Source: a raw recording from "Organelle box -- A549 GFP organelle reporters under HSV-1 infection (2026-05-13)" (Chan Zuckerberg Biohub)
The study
Live A549 human lung adenocarcinoma cells, each well carrying one GFP-tagged organelle marker, are left uninfected or given mCherry-tagged herpes simplex virus 1 (HSV-1) at MOI 3 and imaged by spinning-disk confocal.

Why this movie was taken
It is one field of many in a systematic collection, not chosen for what it shows. This is infected well B5 (15 fields); uninfected control fields with the same marker are from well A5. Top left: GFP-RPL36, a ribosome marker, as a maximum projection that may not span the cells' whole depth. Top right: label-free phase reconstructed from brightfield, one plane. Bottom left: the virus's mCherry, which fills infected cells, one plane. Bottom right: Hoechst (DNA), one plane. Eight frames, at 0, 3, 6, 9, 12, 15, 18 and 21 h after virus was added; 0.352 µm per pixel. Cells can move, divide or detach unseen between frames. Contrast is fixed, with gamma 0.7 on fluorescence; the brightest parts can saturate. Bleaching, drift and focus are uncorrected. Fields of one well may overlap and are not independent replicates.

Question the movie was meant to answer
What happens, if anything, to the ribosome marker, viral mCherry signal, nuclei and cell shape over 21 h after HSV-1 is added, and when?

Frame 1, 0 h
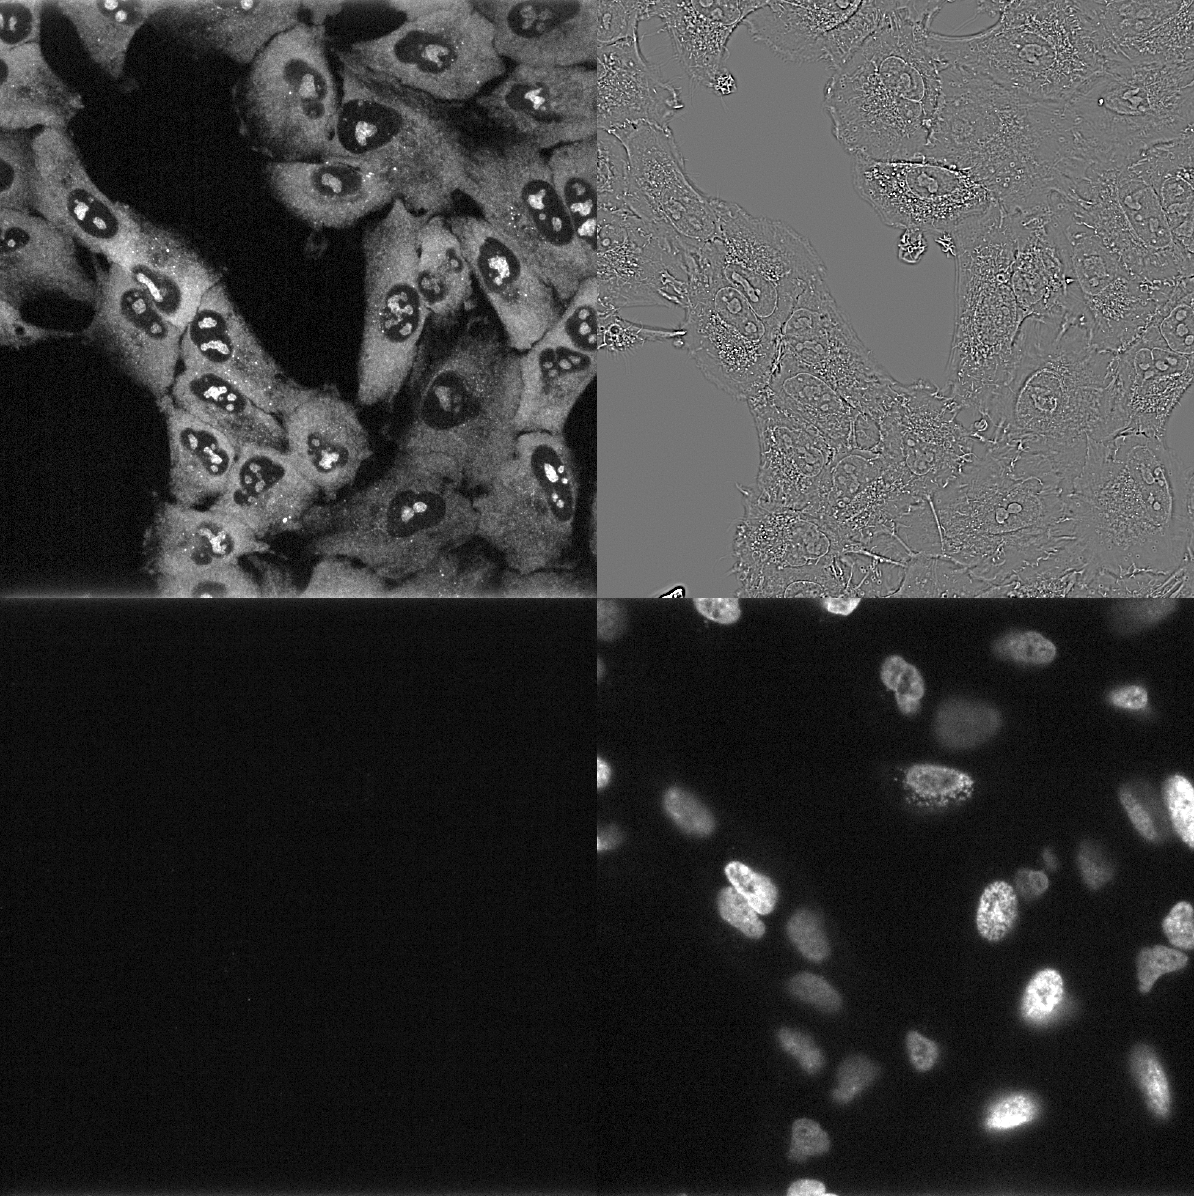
These A549 cells are building ribosomes, and GFP-RPL36, a protein of the large subunit, marks both ends of that production line. Ribosomal proteins are made in the cytoplasm, imported into the nucleus and assembled with new rRNA in nucleoli, and the finished subunits are then exported to translate mRNA. The marker fits this cycle: it is bright in compact, often multiple nucleoli, low in the surrounding nucleoplasm, and spread through the cytoplasm, where most ribosomes work. It reports where the tagged protein is, not how fast ribosomes are made or used.

HSV-1 tests this system because it needs host ribosomes to make its proteins, yet it transcribes and copies its DNA in the nucleus. In other work, it degrades host mRNA, pushes host chromatin to the nuclear edge and disrupts nucleoli.

None of that is evident yet. Viral mCherry is at background, as expected before entry and reporter expression, so it cannot show which cells have taken up virus. Most cells are flat and spread in a patchy sheet with open gaps, and most nuclei are smooth ovals. One granular cell bordering the gap has Hoechst-positive specks around its nucleus, so it was probably stressed already; a few nuclei are lobed. These features should not later be credited to infection.

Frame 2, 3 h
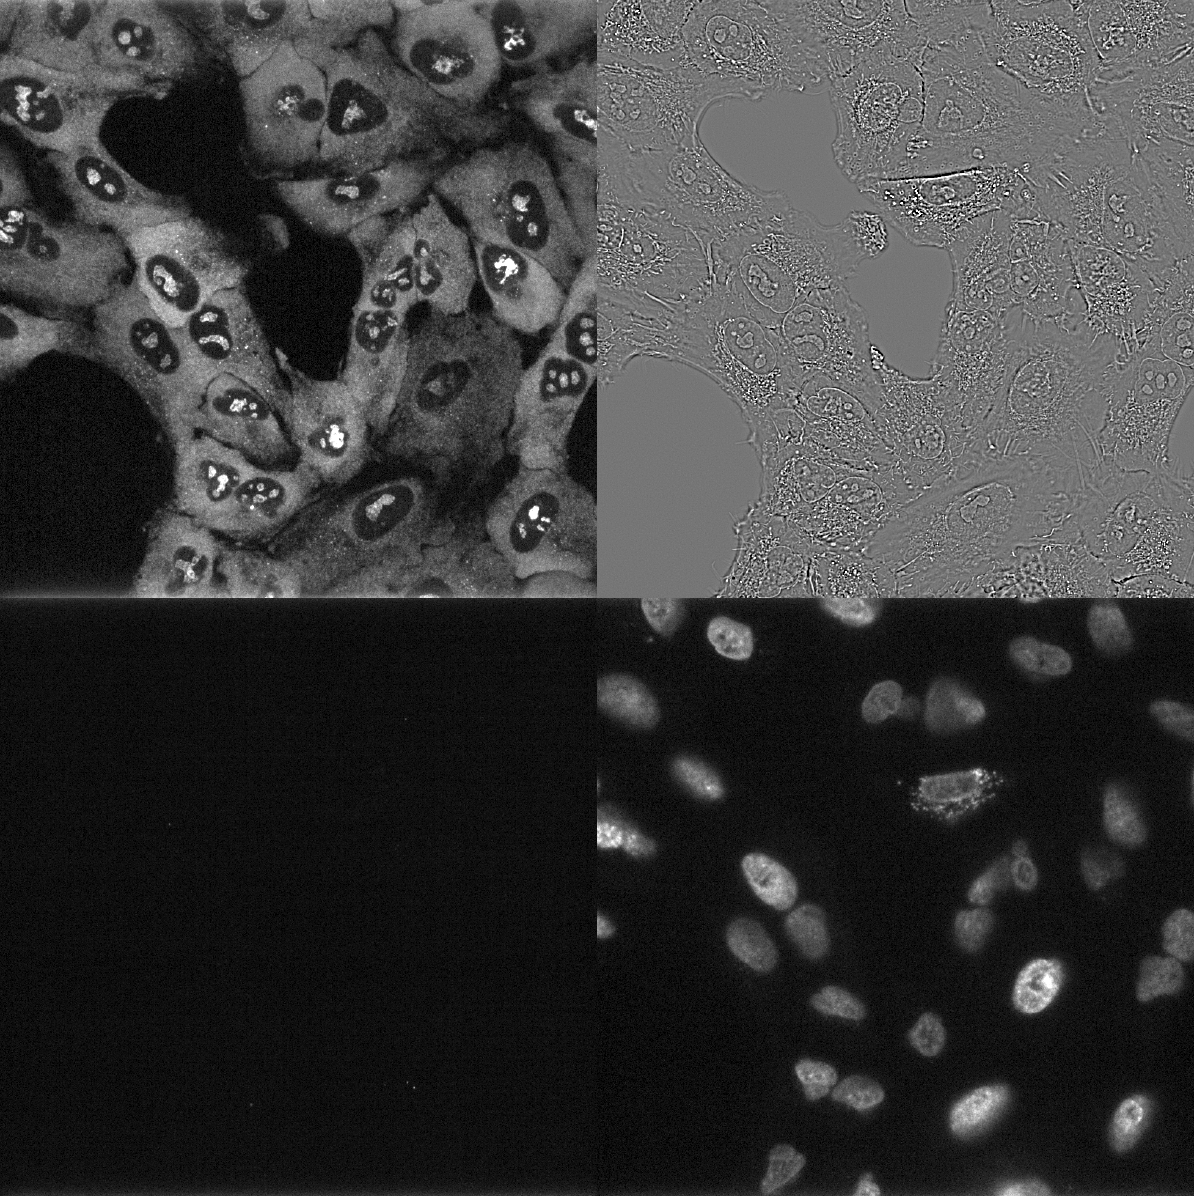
The cells still run as an uninfected sheet would: they keep crawling and making ribosomes, with no sign yet that HSV-1 has taken over. Cells along the borders have spread into the central gap and narrowed it, which is ordinary A549 motility. GFP-RPL36 still fills compact, bright nucleoli within darker nucleoplasm and a broadly labelled cytoplasm, so any early viral activity has not visibly redistributed this subunit protein.

Viral mCherry remains at background; the few isolated specks do not fill any cell. Virus may already have entered and begun expressing early genes, but the reporter cannot yet show this. Many nuclei look dimmer with Hoechst, yet remain mostly smooth and oval without marginated chromatin, so bleaching or focus is a likelier cause than DNA loss.

The granular cell is still attached with visible nucleoli, while its Hoechst specks spread farther around a still intact nucleus. They may be dye or DNA in cytoplasmic vesicles, so my earlier reading of stress is only tentative.

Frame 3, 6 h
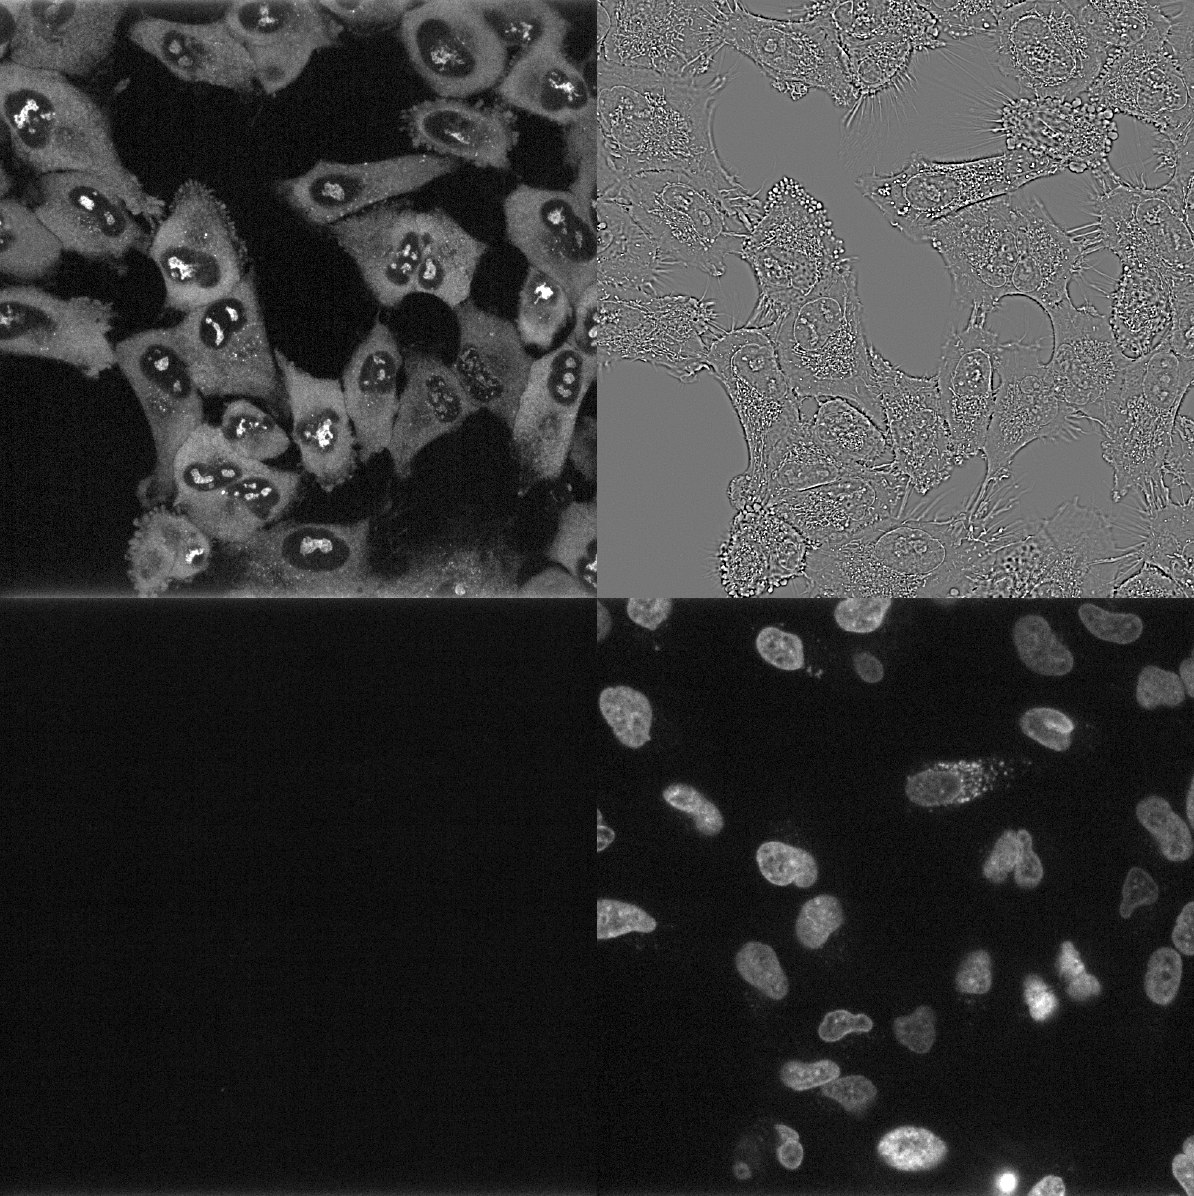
The sheet has reversed course: cells that were spreading into the gap are now pulling in, and infection is the likely reason. Neighbours separate and gaps widen, so cells cover about 57% of the field instead of 72%, and many edges are scalloped or beaded, with fine straight retraction fibres still holding the substrate. Adhesions and cortical actin are probably being remodelled. Uninfected fields with the same marker kept spreading over these 3 h, while other fields of this infected well also retracted, so imaging light alone is an unlikely cause. A difference between the two wells remains possible. Viral mCherry is still at background, so retraction comes before a visible reporter. Loss of cell contacts and rounding are classic HSV-1 cytopathic changes in other work (PMC10317221).

Ribosome production sites have not collapsed: most nuclei keep compact, bright RPL36-filled nucleoli, and cytoplasmic label persists. The exception is a pair of neighbouring cells, probably daughters of the large, weakly labelled cell, with small, Hoechst-bright, irregular nuclei and many fine nucleoli. That suits nucleoli reforming after a division between frames better than viral disruption.

Other nuclei are sharper, some indented, without clear chromatin margination; their sharpness supports focus as the cause of the 3 h dimming.

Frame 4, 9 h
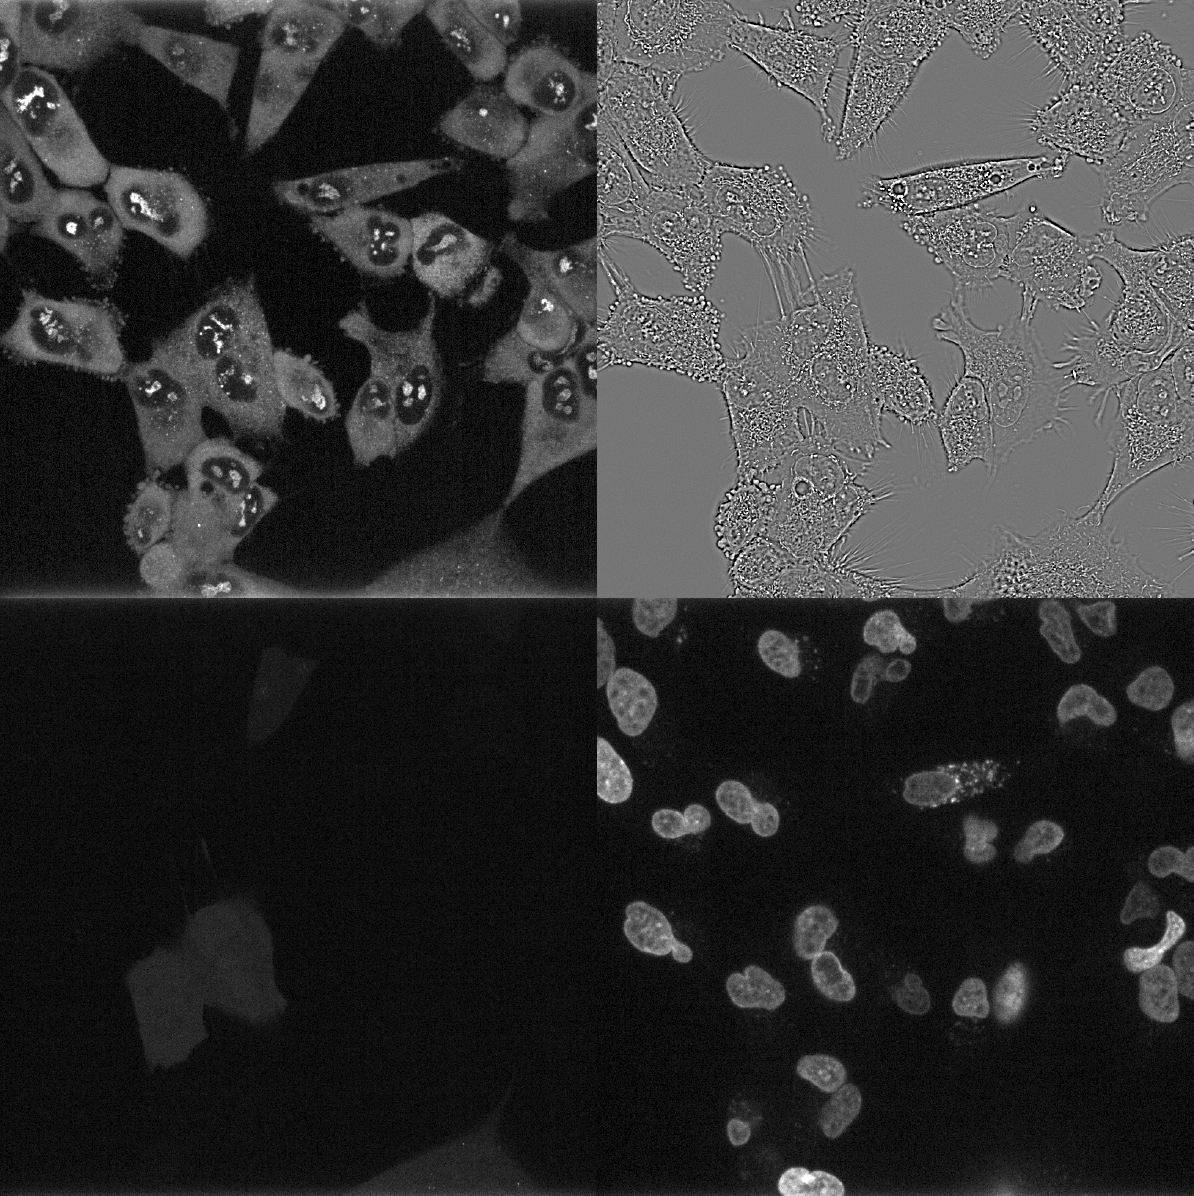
HSV-1 has now moved far enough through its programme for its mCherry to accumulate: the first signal above background faintly fills about four cells, including two touching neighbours below the gap, with a weaker trace at the upper right border. The other cells have not proved uninfected; they may be slower, or below detection.

The virus also appears to be starting on the nucleus. In two of the positive cells, nuclei have a Hoechst rim around a darker interior, stronger than in any uninfected nucleus measured at this time. This is probably early chromatin margination; in other cells it accompanies growth of viral replication compartments (PMC6832731). Many other nuclei are lobed or budded, also in negative cells, which contractile squeezing could explain.

The rest of the sheet keeps pulling apart. Gaps widen, and retraction fibres stretch between separating neighbours. mCherry-negative cells retract too, while some positive ones stay spread, so contraction does not follow the reporter. The granular cell is narrower and holds round vacuoles that exclude RPL36.

Ribosome production sites mostly persist. One positive cell now contains two nuclei with threadlike or scattered nucleoli, perhaps early disruption, but its positive neighbour's remain compact. The small cell that lay against it at 6 h is no longer separate, so the second nucleus probably came from fusion, though overlap or an unseen division is possible. A weakly labelled cell near the earlier daughters has larger, compact nucleoli; if it is one of them, that supports recovery after division.

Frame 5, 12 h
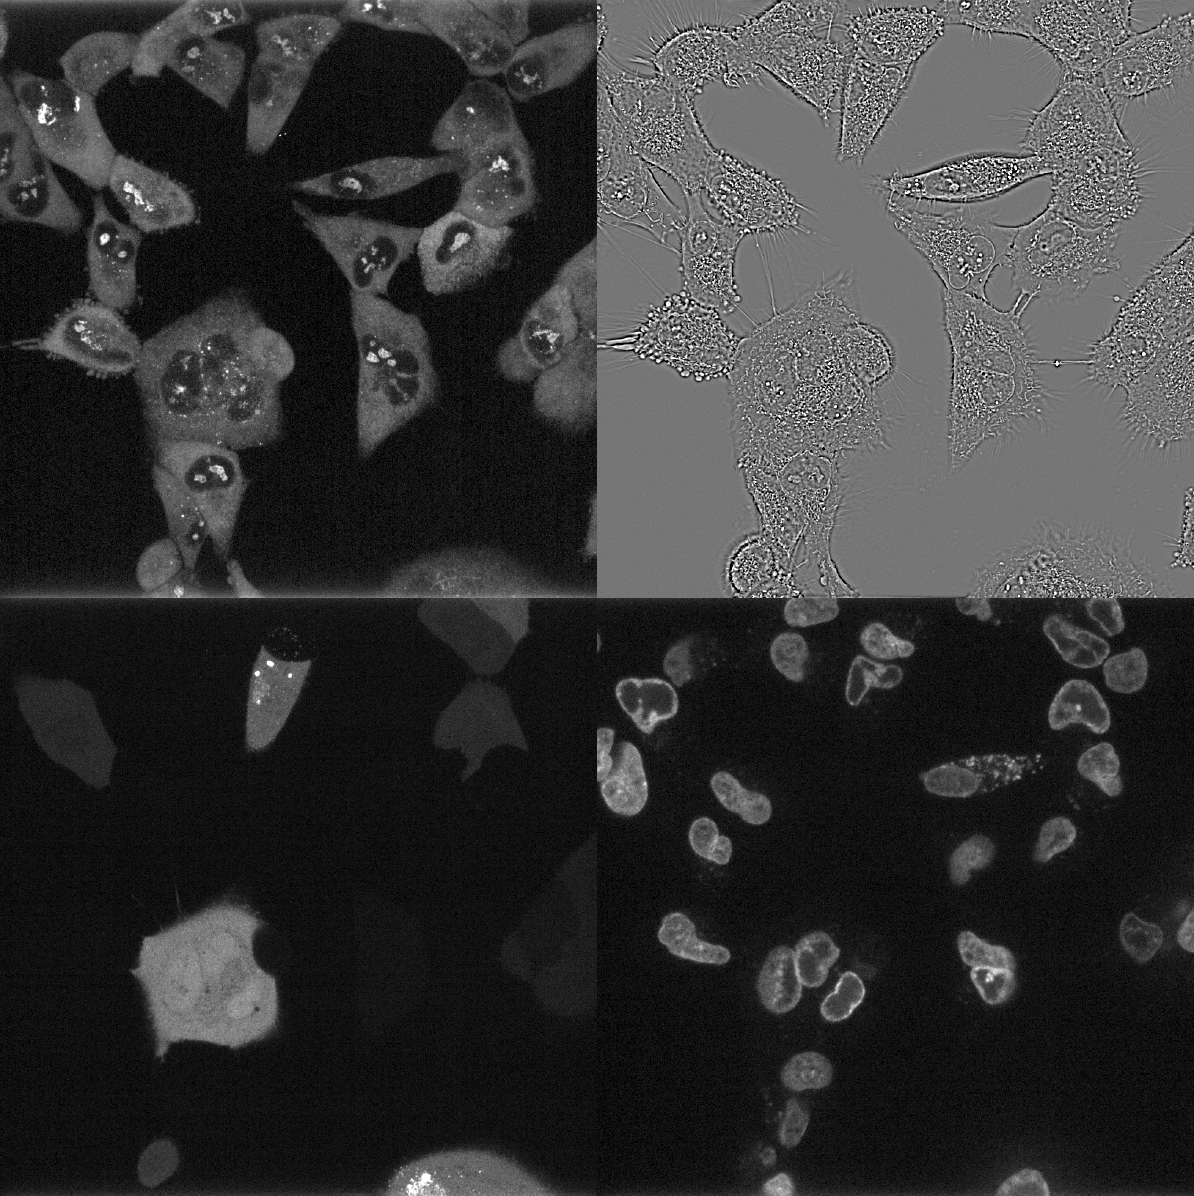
HSV-1 has entered a phase of visible nuclear takeover. In several nuclei Hoechst now outlines a bright rim and folds around a dark interior, a much stronger margination than the first rims at 9 h, probably displaced by viral replication compartments. About ten cells show mCherry, and the earliest have brightened roughly sixfold. Strong margination also appears in faintly mCherry-positive cells, so reporter level does not predict the nuclear change.

The two positive neighbours below the gap now share one outline, even mCherry and three nuclei, which suggests fusion driven by viral glycoproteins, though overlap is hard to exclude. This strengthens fusion as an explanation for the two nuclei at 9 h.

Ribosome production sites respond unevenly. RPL36 is dispersed into small spots in and around the probable syncytium's nuclei, yet one weakly positive cell with strong margination keeps bright nucleolar clumps. Nucleolar breakdown is therefore not simply coupled to chromatin displacement.

mCherry also forms bright puncta in two strongly positive cells, possibly aggregates or vesicles. The granular cell remains mCherry-negative with an intact nucleus.

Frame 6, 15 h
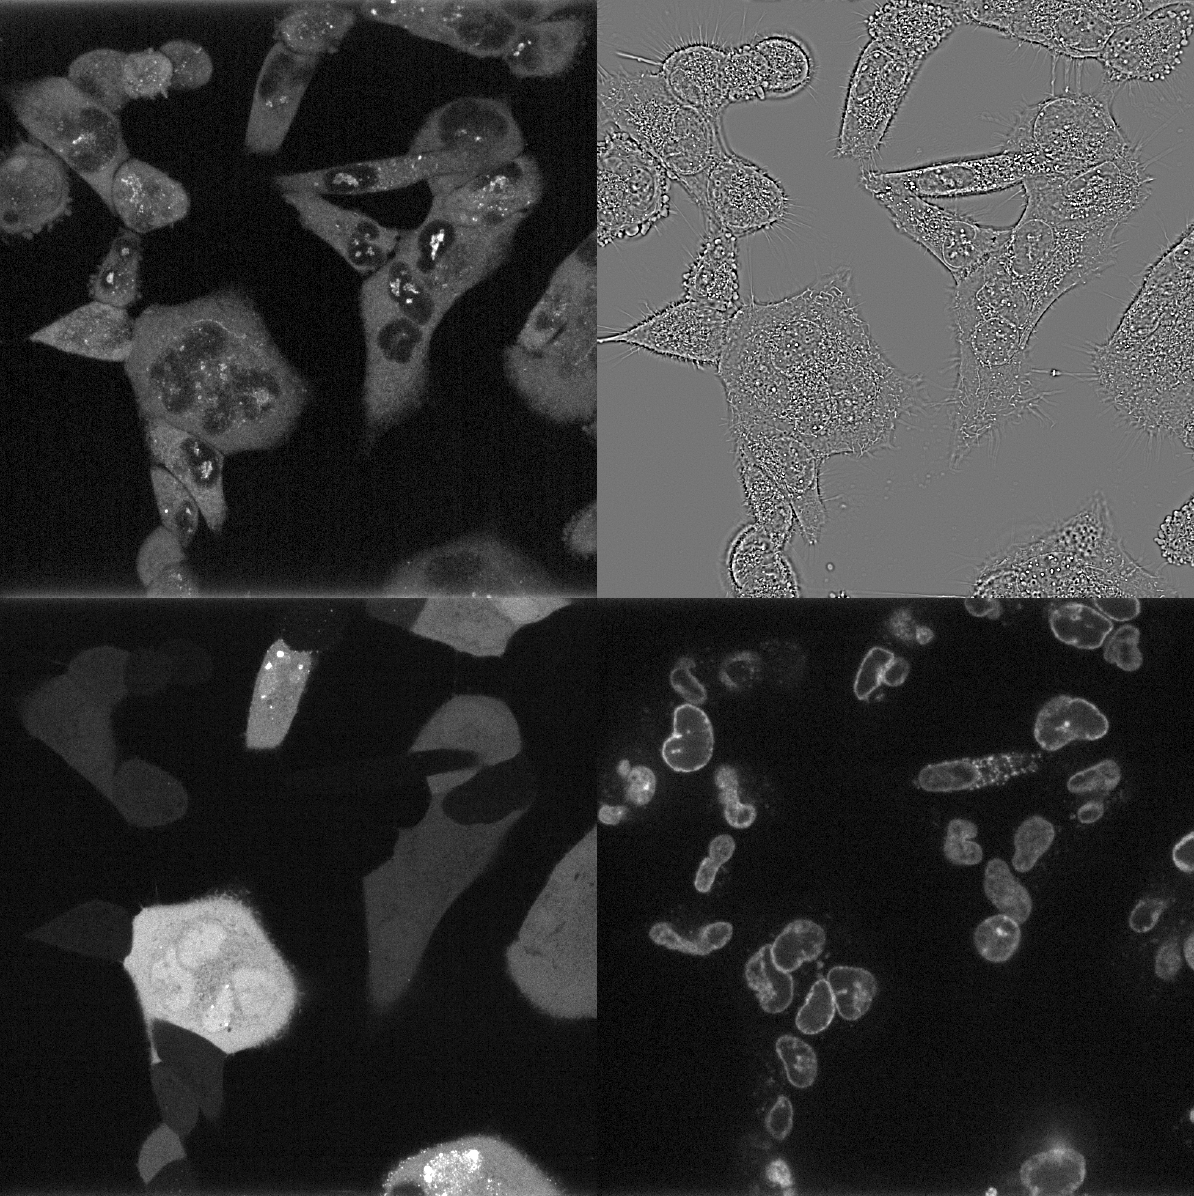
Virus-driven cell fusion now looks clearly under way. The syncytium has absorbed the small mCherry-negative cell bulging at its side: its notch is gone, mCherry fills the space, and it holds four nuclei, one probably the neighbour's. To its right, the two-nucleus cell and an adjacent cell also appear to have merged, sharing faint, even mCherry and three nuclei. Viral glycoproteins at cell surfaces probably drive this, so some faint mCherry may be inherited cytoplasm rather than new expression.

Ribosome production sites fail on different schedules. The marginated cell that kept bright nucleoli at 12 h now has only weak, scattered RPL36, so nucleolar breakdown can follow chromatin displacement. The newer syncytium keeps compact nucleoli in two nuclei. Cytoplasmic RPL36 persists throughout.

mCherry has spread to many more cells. Even the granular cell now stands just above background across its spindle-shaped body, as does a neighbour beside the upper-right positive cell, so both are probably infected but late. A negative cell at the left edge has rounded, with small, bright, fragmented-looking nuclei, possibly dying.

